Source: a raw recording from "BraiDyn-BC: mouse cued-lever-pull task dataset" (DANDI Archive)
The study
Water-restricted, head-fixed mice learn over 15 sessions to pull a lever with the right forelimb within 1 s of a tone and hold it for a water drop, while the dorsal cortex is imaged. The collection (25 mice) was made to relate cortex-wide activity to movement and to behavioural change during learning.

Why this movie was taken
One of many routine recordings, not chosen for its content; training day 10, awake male VGluT1-Cre::Ai162 mouse, 139 days old. GCaMP6s in excitatory neurons, imaged through the intact skull, reports population calcium, not single cells. Left panel: blue-excited fluorescence, fixed contrast. Right panel: blue minus violet dF/F (brighter = more active), relative to each pixel's 25th percentile in the clip, -11.7% (black) to +37.2% (white); some blood-flow signal may remain on vessels. Olfactory bulbs top, visual cortex bottom, left hemisphere left. 199 frames, 0-59.4 s, about 0.3 s each (9 raw frames averaged), so faster events are blurred. No spatial scale. Tones (0.2 s): successful pull 39.0, 55.9 s (water 39.8, 56.5 s); too short a pull 45.0 s; missed 3.8, 8.5, 12.9, 17.5, 22.2, 26.5, 30.9, 35.0, 51.0 s. Other pulls: 0.0-0.3, 46.9, 52.1-52.3, 59.0 s. Main licking: 16.0-25.5, 26.5-28.0, 31.4-37.3 (intermittent), 39.5-43.3, 45.4-47.1, 50.9-52.5, 56.3-57.8 s.

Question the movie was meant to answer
Does activity across the dorsal cortex change around tones, pulls, licking or water, and if so where and when?

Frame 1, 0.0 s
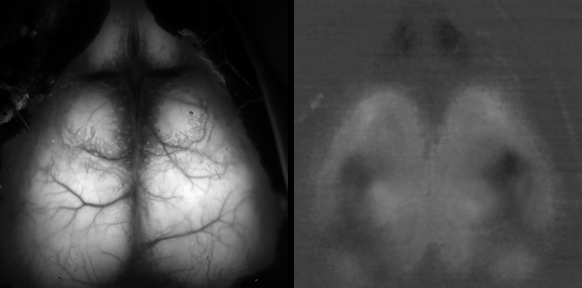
This is the dorsal cortex of an awake mouse, seen through the skull: two hemispheres, with the olfactory bulbs in front, motor areas behind them, limb and whisker somatosensory areas further back and to the side, retrosplenial cortex along the midline and visual cortex at the rear. Excitatory (VGluT1) neurons carry GCaMP6s, so when a population fires, calcium enters and its area brightens, with a decay slow enough to outlast the spikes. Long-range and callosal axons link these areas, so activity is often shared and bilateral. The session will test how they respond to tones, right-forelimb pulls, licking and water; from other work, right-limb movement should engage left sensorimotor cortex most, and licking the anterolateral motor areas.

The cortex is now in a moderately active, uneven state, while a pull outside any tone is under way. Both frontal rims and a pair of medial parietal patches sit somewhat above their low reference, whereas lateral patches in both hemispheres, probably whisker-related somatosensory cortex, lie near or below it, more so on the right. This near-symmetry shows no clear left forelimb focus. With no earlier frame, I cannot tell whether the pattern belongs to the pull or to ongoing activity.

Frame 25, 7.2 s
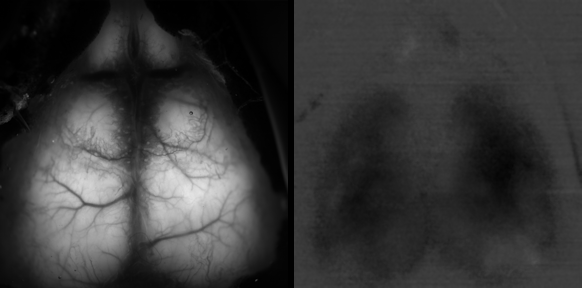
The cortex passed through a broad bilateral activation, a shallow lull and a partial rebound, and has now dropped into a widespread low. At 0.9-1.2 s, under a second after the pull ended, excitatory populations were active across both hemispheres, strongest in the paired medial parietal patches (probably hindlimb and trunk somatosensory cortex, about 24% above reference), with the olfactory bulbs also raised. The load sensor averaged twice its session mean over these first 2 s, so a whole-body movement fits this symmetry better than a right-forelimb command. By 2.4 s activity persisted mainly in lateral, probably whisker and face, somatosensory cortex, and by 3.6 s it was fading.

The missed tone at 3.8 s drew no comparable response: at 4.2 s most of the cortex still lay near or below reference. Somatosensory areas then recovered modestly by 4.8 s and posterior visual areas by 5.4 s, without a pull or licking, too late for a direct auditory volley. At 7.2 s most of the cortex is below reference, deepest in right lateral cortex, probably a shared lull in firing, although imperfectly corrected blood flow could deepen it.

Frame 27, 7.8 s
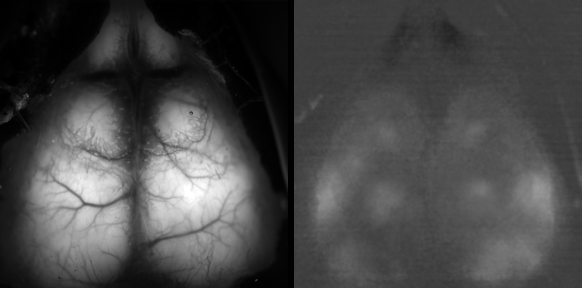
The cortex leaves its lull within about 0.6 s, as excitatory populations in both hemispheres become active again. At 7.5 s medial frontal areas, the far lateral margins and right visual cortex recover first, while right lateral sensorimotor cortex still lags. By 7.8 s that gap has filled, and paired foci stand out in the far lateral cortex (strongest, probably whisker or adjoining somatosensory or auditory cortex), the medial parietal patches and, more weakly, the frontal motor areas. Right visual cortex remains more active than left. The olfactory bulbs instead fall below reference.

This rise precedes the 8.5 s tone and coincides with no listed pull or licking, and the load sensor shows only average body movement, so it is not a response to that tone. Paired foci fit spontaneous activity shared through callosal and thalamocortical circuits, or an unrecorded whisker movement. Such a rapid, patterned recovery favours a lull in firing over slow blood flow as the main cause of the earlier low.

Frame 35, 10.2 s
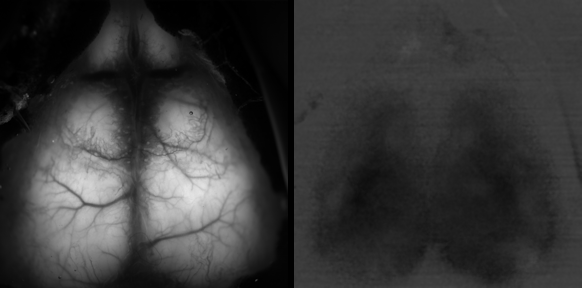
The cortex completes one spontaneous-looking burst and falls into another lull, about 3 s after the one at 7.2 s and already as deep on average. By 8.1 s, before the tone, excitatory activity had already spread from the far lateral foci along a bilateral band toward anterolateral frontal cortex, probably involving face and mouth sensorimotor areas, though no main licking is listed.

After the 8.5 s tone, this band weakens rather than surging. Visual cortex in both hemispheres and the olfactory bulbs are somewhat more active by 8.7-9.0 s, but both were already rising or recovering, so a tone contribution is unproven. With no pull following, no forelimb activation is evident.

Medial frontal cortex quiets first; lateral somatosensory and visual areas last until about 9.6 s. By 10.2 s both hemispheres are well below reference, deepest in left lateral parietal cortex. A shared drop in firing, with calcium clearing, probably explains this, although delayed blood inflow, incompletely corrected, could deepen it.

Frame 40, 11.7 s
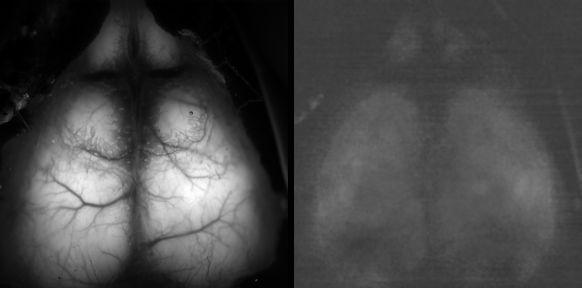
The lull deepens and then ends in a coordinated bilateral reactivation, medial areas first and lateral somatosensory cortex last. From 10.2 to 10.8 s the populations diverge. Lateral, probably whisker and adjoining limb, somatosensory areas sink to their lowest level so far in both hemispheres, while cortex along the midline and a right posterolateral visual patch recover. Retrosplenial and medial visual areas rise further by 11.1 s. Between 11.1 and 11.4 s the lateral areas rebound sharply, and by 11.7 s activity favours frontal motor and far lateral cortex, strongest on the right, as posterior medial areas ease. The olfactory bulbs also rise above reference.

No tone, pull or main licking falls in this interval, and the load sensor reads half its session average, so this looks like internally generated activity during quiet wakefulness, or a whisker movement that was not recorded. The low point comes about 3.6 s after the one at 7.2 s, which itself followed a shallower dip by 3 s, suggesting a slow cortex-wide fluctuation, though so few cycles cannot establish a rhythm. Blood flow may have deepened the trough, but the abrupt rebound favours renewed firing.

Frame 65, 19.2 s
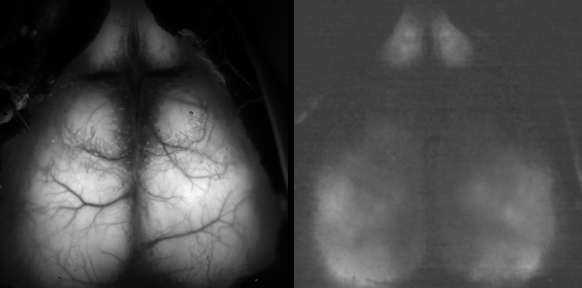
Excitatory activity shifts repeatedly among sensory territories, in two bilateral surges around the two missed tones here. At 12.9 s, as the first tone begins, left-weighted lateral somatosensory and posterolateral visual populations are already active, just after brief lick contacts. They then nearly double, peaking at 13.8 s along the lateral band and into frontal cortex, so the tone may have added to ongoing activity but did not start it. By 15.6 s the medial parietal and retrosplenial areas fall below reference while lateral foci persist, and by 16.5 s most of the cortex is quiet, 6 s after the previous trough, which weakens the idea of a regular cycle.

Licking begins at 16.0 s, yet at 16.8 s visual cortex predominates and anterolateral motor areas show no strong rise. Far lateral cortex (probably whisker or auditory), medial parietal patches and the olfactory bulbs climb from 17.1 s, before the 17.5 s tone, and peak at 18.0-18.6 s with a weaker, left-biased frontal motor focus. No pull follows. The tone may have amplified this build-up, but licking, arousal, whisking or sniffing could equally drive it. By 19.2 s frontal activity has faded and the lateral peaks have eased, while posterior sensory areas and bulbs remain active.

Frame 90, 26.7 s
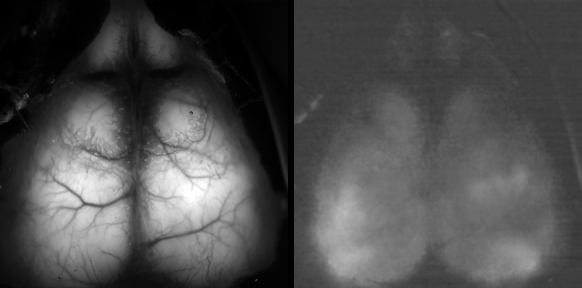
Excitatory activity contracts to a few sensory foci during licking, then expands abruptly across both hemispheres just after the next missed tone and lick onset. By 20.4-21.6 s most of the cortex has quieted while posterolateral visual patches and, more weakly, far lateral cortex stay active. The right olfactory bulb outlasts the left, perhaps through unequal nasal input. Sustained licking, with above-average body movement over 20-22 s, therefore does not by itself keep the dorsal cortex broadly active.

At 22.8 s, 0.6 s after the 22.2 s tone, anterolateral frontal areas rise modestly, more on the right, possibly with licking or the tone, while parietal somatosensory cortex drops. That bilateral low deepens by 24.3 s, sparing far lateral foci, lifts by 25.5 s as licking stops, and returns at 26.1 s.

Between 26.4 and 26.7 s, as tone and renewed licking coincide at 26.5 s, medial parietal cortex jumps from below reference to about 10% above it. Activity now spans medial frontal, somatosensory, visual and retrosplenial cortex, strongest in left posterolateral cortex. No pull follows, so sound, licking, body movement or arousal could drive it; the averaging cannot separate tone from lick.

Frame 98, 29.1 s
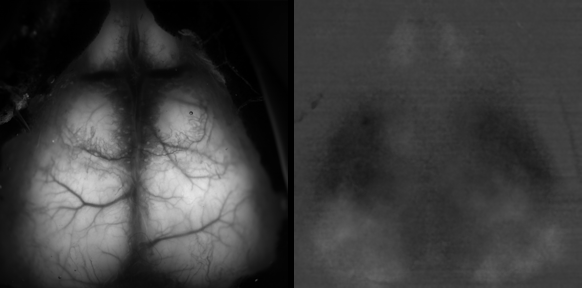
The surge around the missed 26.5 s tone grows, reorganises, then collapses. By 27.0 s excitatory populations in both hemispheres are more active, most in left posterolateral cortex, while the olfactory bulbs dip briefly. By 27.6 s right visual activity has eased and a broad right parietal, probably limb, trunk and whisker somatosensory, territory has strengthened. The left focus narrows to a wedge whose sharp rear edge lies well behind the large draining vein, probably near an areal border with visual cortex. The bulbs have recovered, so they do not simply follow the cortex.

Activity persists to 28.2 s, then falls steeply by 28.8 s, after licking stops at 28.0 s and as body movement drops from above to well below average. At 29.1 s anterolateral sensorimotor cortex is below reference bilaterally, while posterolateral sensory areas stay slightly active. Loss of orofacial drive could contribute, but earlier licking without broad activation argues against licking alone. So fast a fall suggests firing dropped sharply as calcium cleared; residual blood-flow signal may deepen the low. With no pull, a transient movement or arousal response is plausible.

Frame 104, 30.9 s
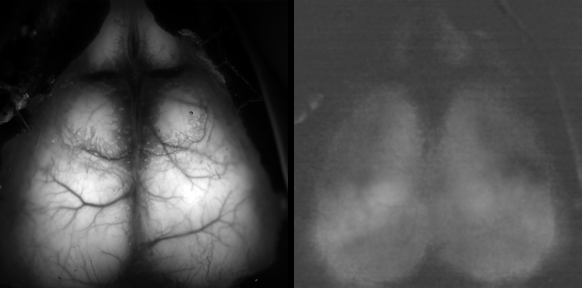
Lateral sensorimotor cortex sinks into a profound bilateral lull, then the hemispheres reactivate abruptly around the next tone. From 29.1 to 30.3 s the low deepens and widens through probable face, whisker and forelimb areas, passing the lower display limit, so its full depth is hidden. Posterior sensory activity fades by about 30.0 s, whereas medial frontal cortex stays near reference. With no pull or main licking, reduced firing and calcium clearance during quiet wakefulness probably explain this, with residual blood-flow signal possibly adding depth.

By 30.6 s, before the 30.9 s tone, the lateral lows are shrinking and medial frontal cortex is rising. At 30.9 s activity spans both hemispheres, strongest in the medial parietal patches and a left posterolateral band; right lateral cortex lags, as in earlier recoveries. The tone may have amplified this surge, but did not start the recovery, and 0.3 s averaging cannot separate their timing. Main licking resumes only at 31.4 s, so preparatory arousal or unrecorded movement remains possible.

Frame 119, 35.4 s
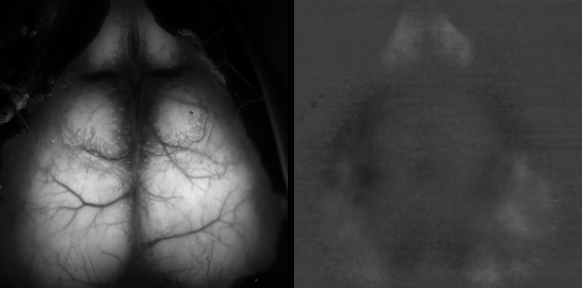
The post-tone surge moves outward from limb and trunk somatosensory cortex to lateral sensory areas, then dies away when licking pauses. By 31.8 s, excitatory activity fills a rounded right parietal territory and a left medial parietal patch, while right far lateral cortex still lags. It joins by 32.4 s, when a right lateral band, probably whisker somatosensory cortex, becomes strongest and frontal motor areas are active bilaterally.

Medial parietal and retrosplenial populations then quiet, while lateral foci, right posterior visual cortex and the bulbs persist, with a second lateral rise at 34.2 s. The bulbs ease at 32.4 s and peak near 34 s, well after the cortical peak. Body movement is above average over 32-34 s, so this sequence could reflect a body movement or arousal giving way to whisking and sniffing, which are not recorded.

Lick contacts cease at 34.3 s, and activity falls from 34.5 s. At 35.4 s, 0.4 s after another missed tone, it is still falling, and left lateral sensorimotor cortex is below reference. So far this tone evokes no broad response, suggesting that earlier surges depended on brain state or movement more than on sound alone.

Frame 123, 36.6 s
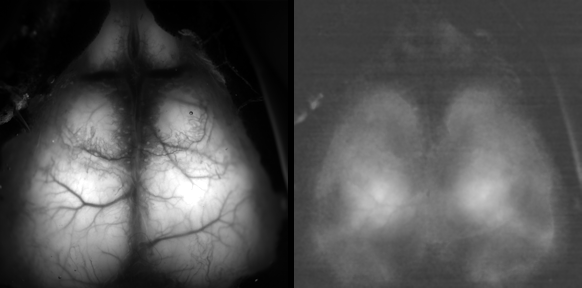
The cortex completes a brief lull and then reactivates across both hemispheres, strongest in probable hindlimb and trunk somatosensory cortex. Excitatory activity falls further by 35.7 s in frontal and lateral sensorimotor areas. By 36.0 s frontal cortex is back near reference and posterolateral sensory areas are slightly active, while paired lateral foci still lag, without the right-sided delay of some earlier recoveries. Most areas rise together by 36.3 s; by 36.6 s the medial parietal patches are strong and symmetrical, frontal motor areas are active, and the olfactory bulbs have dropped, as they did in the 27.0 and 32.4 s surges.

The missed 35.0 s tone is therefore followed by a broad response, but 1.0-1.6 s later, too late for a direct auditory volley. No pull occurs. The lull fell within a pause in lick contacts, and the surge begins as they resume at 36.0 s, with body movement well above average over 36-38 s. Movement accompanying a licking bout, or arousal, is therefore likelier than sound; faint vessel outlines at 36.0-36.3 s could reflect residual blood-flow signal, but not these broad foci.

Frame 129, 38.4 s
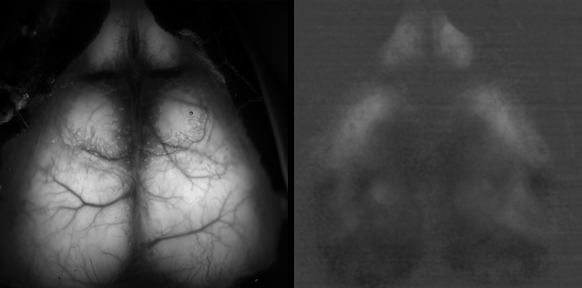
The body-somatosensory surge peaks and dies away, leaving excitatory activity in a bilateral anterolateral frontal band, probably face, mouth and adjoining forelimb sensorimotor cortex. The medial parietal patches peak at 36.9 s, during strong body movement, then fade as activity shifts laterally, most clearly into right somatosensory cortex by 37.5-37.8 s. The olfactory bulbs recover from 36.9 s and stay active as the cortex declines, repeating their lag after the 32.4 s surge, perhaps through sniffing.

The anterolateral band strengthens at 38.1 s as the rest fades, and by 38.4 s midline, medial frontal and visual populations have dropped below reference; only a faint left medial parietal focus remains behind it. Main licking ended at 37.3 s, so listed licking does not explain the band; unrecorded mouth or whisker movement might. It precedes the 39.0 s tone and the successful pull, so motor readiness is possible, but it lacks a left forelimb bias, and a similar band at 8.1 s preceded a missed tone.

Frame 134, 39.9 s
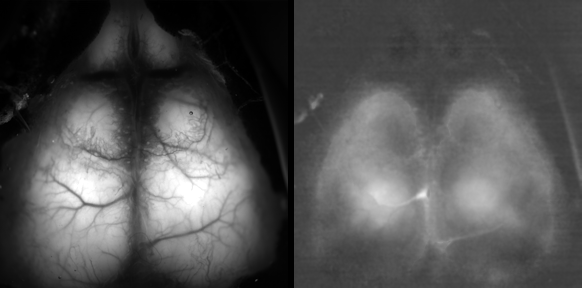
The cortex leaves a deep lull for a strong bilateral surge around the first successful pull. Before it, lateral somatosensory populations sink to their low at 39.0 s, as the tone arrives, while the anterolateral band fades and the olfactory bulbs lose their raised activity. That fading weakens my suggestion of sustained motor readiness.

By 39.3 s medial and frontal cortex recover slightly while the lateral lows begin to shrink. The steep rise comes by 39.6 s, during the pull and lick onset but before water at 39.8 s, so water cannot have started it. By 39.9 s probable hindlimb and trunk areas dominate, with frontal motor rims also active and posterior visual cortex weak. Activity now extends more strongly into left lateral sensorimotor cortex, compatible with right-forelimb drive, although the bilateral pattern suggests posture, licking or arousal too. Reward may add to the later rise. Body movement averages only half its usual level over 38-40 s, so the surge begins at or before the onset of any large body movement. The midline and veins brighten sharply without measurable vessel displacement, probably a blood-volume change; vessel constriction can raise apparent fluorescence at movement onset [PMC12119086], so the surge's amplitude is uncertain.

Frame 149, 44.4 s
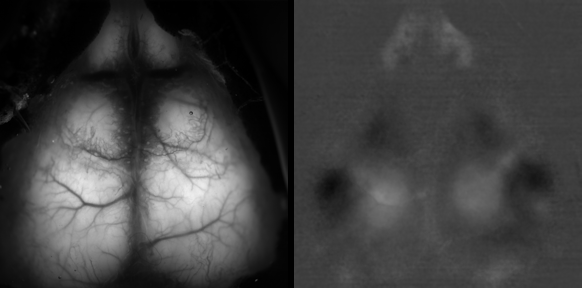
The successful trial becomes a prolonged bilateral activation that outlasts water delivery by about 4 s, then gives way to another lull. By 40.2 s, 0.4 s after water, excitatory activity has climbed to or near the display ceiling in both medial parietal patches (probably hindlimb and trunk cortex), with lateral sensorimotor and frontal motor areas also at their peak. The frontal and lateral parts fade by 41.4-42.0 s, while the parietal foci persist and the olfactory bulbs again rise late. Visual cortex recovers by 42.3 s.

Licking continues throughout, but its earlier bouts lacked this sustained pattern. The load sensor averages 1.9 and 2.3 times its session mean over 40-42 and 42-44 s, the highest pair in the clip, so body movement or drinking posture is the likeliest partner of this parietal activity, with reward-related arousal possible. The slightly stronger side switches from right at 41.4 s to left at 42.0-42.9 s, arguing against a lasting right-forelimb command. Parietal activity grows while the bright vein first fades, so vascular signal alone cannot explain it.

After licking ends at 43.3 s, activity falls quickly, and movement drops to half average. By 44.4 s, before the next tone, far lateral, probably whisker, and frontal motor areas are below reference; weak parietal foci and bulb activity remain.

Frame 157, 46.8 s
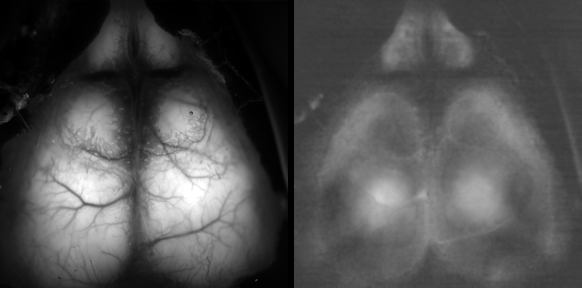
The cortex answers the failed pull with a sequence like that of the rewarded one, but weaker: it leaves a lull, then builds sustained bilateral activity without water. Excitatory activity first falls further, with lateral and frontal sensorimotor areas lowest at 45.0 s, as the tone arrives. By 45.3 s, as the lever moves, medial and frontal areas have recovered while lateral lows persist; by 45.6 s, with licking begun, these have mostly filled. The left parietal response then reaches farther forward and sideways than the right, perhaps including right-forelimb input, but the response becomes more symmetrical.

From 45.9 to 46.8 s the medial parietal patches and anterolateral frontal rims strengthen, and the olfactory bulbs again rise late. Water is therefore unnecessary for this pattern, weakening my reward explanation; pulling, licking posture and arousal, or reward expectation, remain possible. Body movement averages half its usual level over 44-46 s but nearly double over 46-48 s, so it fits the later strengthening better than the first rise. The midline vein signal peaks near 45.9-46.2 s and fades while parietal activity grows, so a blood-volume artefact cannot explain the whole response. The next pull, at 46.9 s, is still to come, so preparation may contribute.

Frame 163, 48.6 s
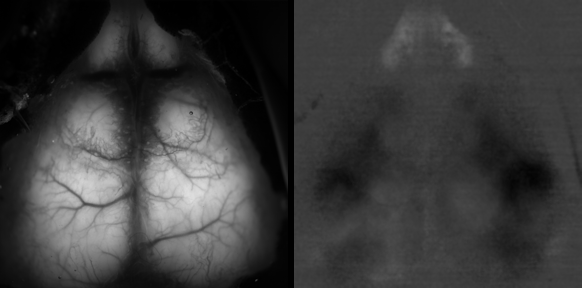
The cortex reorganises its activity after the unprompted pull at 46.9 s, then drops into another lull about a second after licking stops at 47.1 s. Excitatory populations in the anterolateral frontal rims fade by 47.4 s, while the medial parietal foci outlast them and extend forward and laterally by 47.7 s, probably from hindlimb and trunk into forelimb somatosensory cortex. The left extension is a sharper wedge, but the right also spreads, so limb feedback or a postural change fits better than a purely right-forelimb signal.

Far lateral, probably whisker, cortex is already slightly below reference on the right at 48.0 s, and most areas collapse by 48.3 s. By 48.6 s the lows are deepest laterally, more on the right, with only faint parietal activity and weakening bulb activity left. Body movement falls with it, from nearly twice average over 46-48 s to below average over 48-50 s. Activity also fell soon after licking ended at 28.0, 34.3, 37.3 and 43.3 s, suggesting a shared end of movement or arousal.

The midline vein signal flares again around this pull, as it did around the pulls at 39.4 and 45.3 s, probably through a brief blood-volume change.

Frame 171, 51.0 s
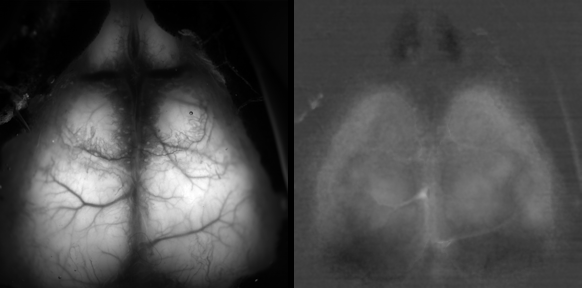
The cortex leaves its deepening lull from front to back, with frontal motor populations active before licking or the tone begins. Weak medial parietal activity fades by 49.5 s as the low spreads from lateral somatosensory into visual cortex; right lateral cortex passes the lower display limit. Small medial and anterolateral frontal foci appear at 49.8 s and merge into a bilateral frontal territory by 50.1 s, while cortex behind it remains deeply quiet. In other work, these areas help prepare licking and forelimb movement; body movement is below average over 48-50 s, so this lead probably reflects preparation or a small, unrecorded face or whisker movement.

By 50.7 s the lateral lows have mostly filled, and by 51.0 s activity spans frontal and somatosensory cortex, just after licking starts at 50.9 s; visual cortex still lags. The missed tone cannot have started this surge. The bulbs fall by 49.5 s, before the cortical recovery, so their dips do not simply accompany surges. Bright veins without measurable vessel displacement suggest a residual blood-volume signal, making the final amplitude uncertain.

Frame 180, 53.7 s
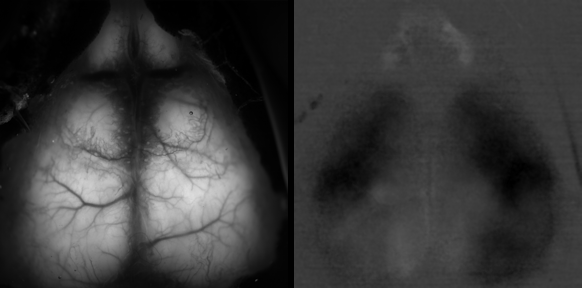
The surge narrows from a broad bilateral activation to body-somatosensory cortex, with a clear left bias around the late pull, then collapses. By 51.6 s excitatory activity is strongest in a left parietal territory reaching forward and laterally, probably from hindlimb into forelimb cortex, while the right focus is smaller. This bias peaks around 51.9-52.2 s, spanning the pull at 52.1 s, just outside the tone's 1 s window. Right-forelimb reaching or grip adjustment could drive it; similar left extensions occurred near the 45.3 and 46.9 s pulls, but one at 26.7 s came without any. Body movement is only average here, which also favours a local limb signal over a whole-body one.

By 52.8 s the left territory has shrunk to a medial patch nearly matching the right, and the vein signal has faded, so artefact cannot explain the remaining foci. The bulbs recover by 51.6 s, again about a second after the cortex. After licking ends at 52.5 s, activity falls steeply; by 53.7 s lateral and frontal sensorimotor areas are deeply low, while medial visual cortex stays slightly raised. This further fall after licking supports a shared end of movement or arousal.

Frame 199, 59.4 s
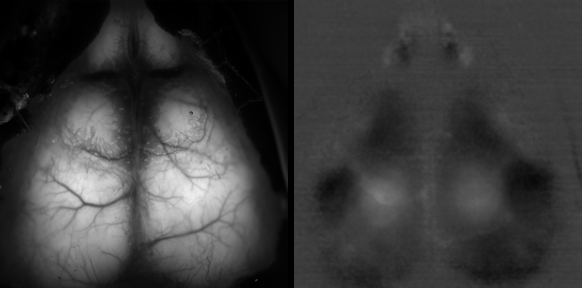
The second successful trial repeats the lull-to-surge sequence with a weaker peak. A partial recovery at 54.6 s fails, and by 55.5 s, before the tone, the cortex reaches its deepest average low of the clip: lateral populations in both hemispheres sink past the lower display limit, with visual cortex and the bulbs also low. Body movement over 54-56 s is the least in the clip, consistent with a still animal. By 56.4 s, after the tone, pull onset at 56.1 s and lick onset but just before water, anterolateral frontal rims, probably orofacial motor cortex, are active while visual cortex and bulbs lag; veins reach their brightest at 56.7 s, so amplitude is uncertain.

Excitatory activity then concentrates in the medial parietal patches by 57.6 s, while the lever is still held, and the bulbs recover late. The right patch enlarges by 58.5 s, after licking and the hold end at 57.8 s and as the vein signal fades, so neither licking, holding nor artefact alone sustains it; posture or arousal may. This slower decline qualifies my link between lick offset and collapse.

By 59.4 s, frontal motor and far lateral areas are low despite the 59.0 s pull. Across the clip, broad activation accompanies successful trials but also occurs without pulls. It follows body movement better than pulls or licking, though movement leaves about a third of its slow variation unexplained.

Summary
Linked sensory, motor and association areas of this mouse's cortex alternated between deep bilateral lulls and broad activation. Through about 26 s, excitatory activity moved among lateral somatosensory, visual and frontal territories, with lulls at 7.2 and 10.2-10.8 s and sensory surges at 13.8 and 18.0-18.6 s, the second with the bulbs. Surges at 26.7-28.2, 30.9-32.4 and 36.3-36.9 s occurred without pulls.

From 39 s, engagement with the lever brought repeated lull-to-surge sequences. Medial or frontal areas recovered first, lateral somatosensory cortex followed, and activity then concentrated in medial parietal patches, probably hindlimb and trunk cortex (39.3-42.9, 45.3-47.7, 50.1-52.8 and 56.4-58.5 s). Shared callosal, thalamic and arousal inputs could produce this symmetry. Deep lateral lows separated these episodes, and by 59.4 s frontal and far lateral cortex was low again while parietal activity remained. Changes in firing probably dominate, though GCaMP decay and residual blood signal affect the timing and depth.

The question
Partly. Activity rose around both successful trials: frontal rims and medial parietal patches led, beginning before water (39.3-39.6 and 56.4 s). The failed pull, without water, produced a similar but weaker pattern (45.6-46.8 s), so a water-specific response is not shown. Left parietal bias at 51.9-52.2 s fits right-forelimb use but was inconsistent. Missed tones had varied outcomes: little immediate broad response at 4.2 or 35.4 s, surges at 18.0, 30.9 and 51.0 s that were rising or recovering beforehand, and an abrupt one at 26.7 s that began as tone and licking coincided. Lick bouts usually began with a cortex-wide rise and ended before a fall, yet licking at 20.4-21.6 s accompanied quiet cortex. Body movement, averaged over 2 s, was the best single correlate of cortex-wide activity (r about 0.8, against 0.4 for licking and near zero for pulls), strongest in the medial parietal patches. Other studies also find movement-related activity across the whole dorsal cortex [PMC8324299]. With two successes, overlapping events and 0.3 s averaging, causes cannot be separated.

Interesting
1. Lateral somatosensory cortex often sinks deepest and recovers last (10.8-11.7, 30.3-32.4, 49.8-51.0 s). It may lose whisker or thalamic drive during quiet wakefulness: the load sensor is below average around all three lows. The pattern is fairly certain, the cause is not. Whisker video, pupil tracking and electrophysiology would test it, with better haemodynamic correction.

2. The olfactory bulbs often dip at surge onset and rise about 0.6-2 s after the cortex (27.0-27.6, 32.4-34.2, 36.6-37.8, 39.9-42.0, 51.0-52.2 s). Changes in sniffing or arousal could explain this. I am fairly sure of the lag, not of its cause. Recording respiration and blocking a nostril would test nasal drive.

3. Medial parietal activity outlasts water and pulls (41.4-42.9, 58.2-58.8 s), perhaps reflecting sustained posture or hindlimb feedback. The first episode coincides with the strongest body movement in the clip, the second with only average movement. Persistence is clear, its meaning uncertain. Body video, paw-force sensors and somatotopic mapping would test it. The left patch's rear edge follows a large vein at 46.8 and 59.4 s, but the wedge at 27.6 s ends well behind that vein, so an areal border remains likely there.

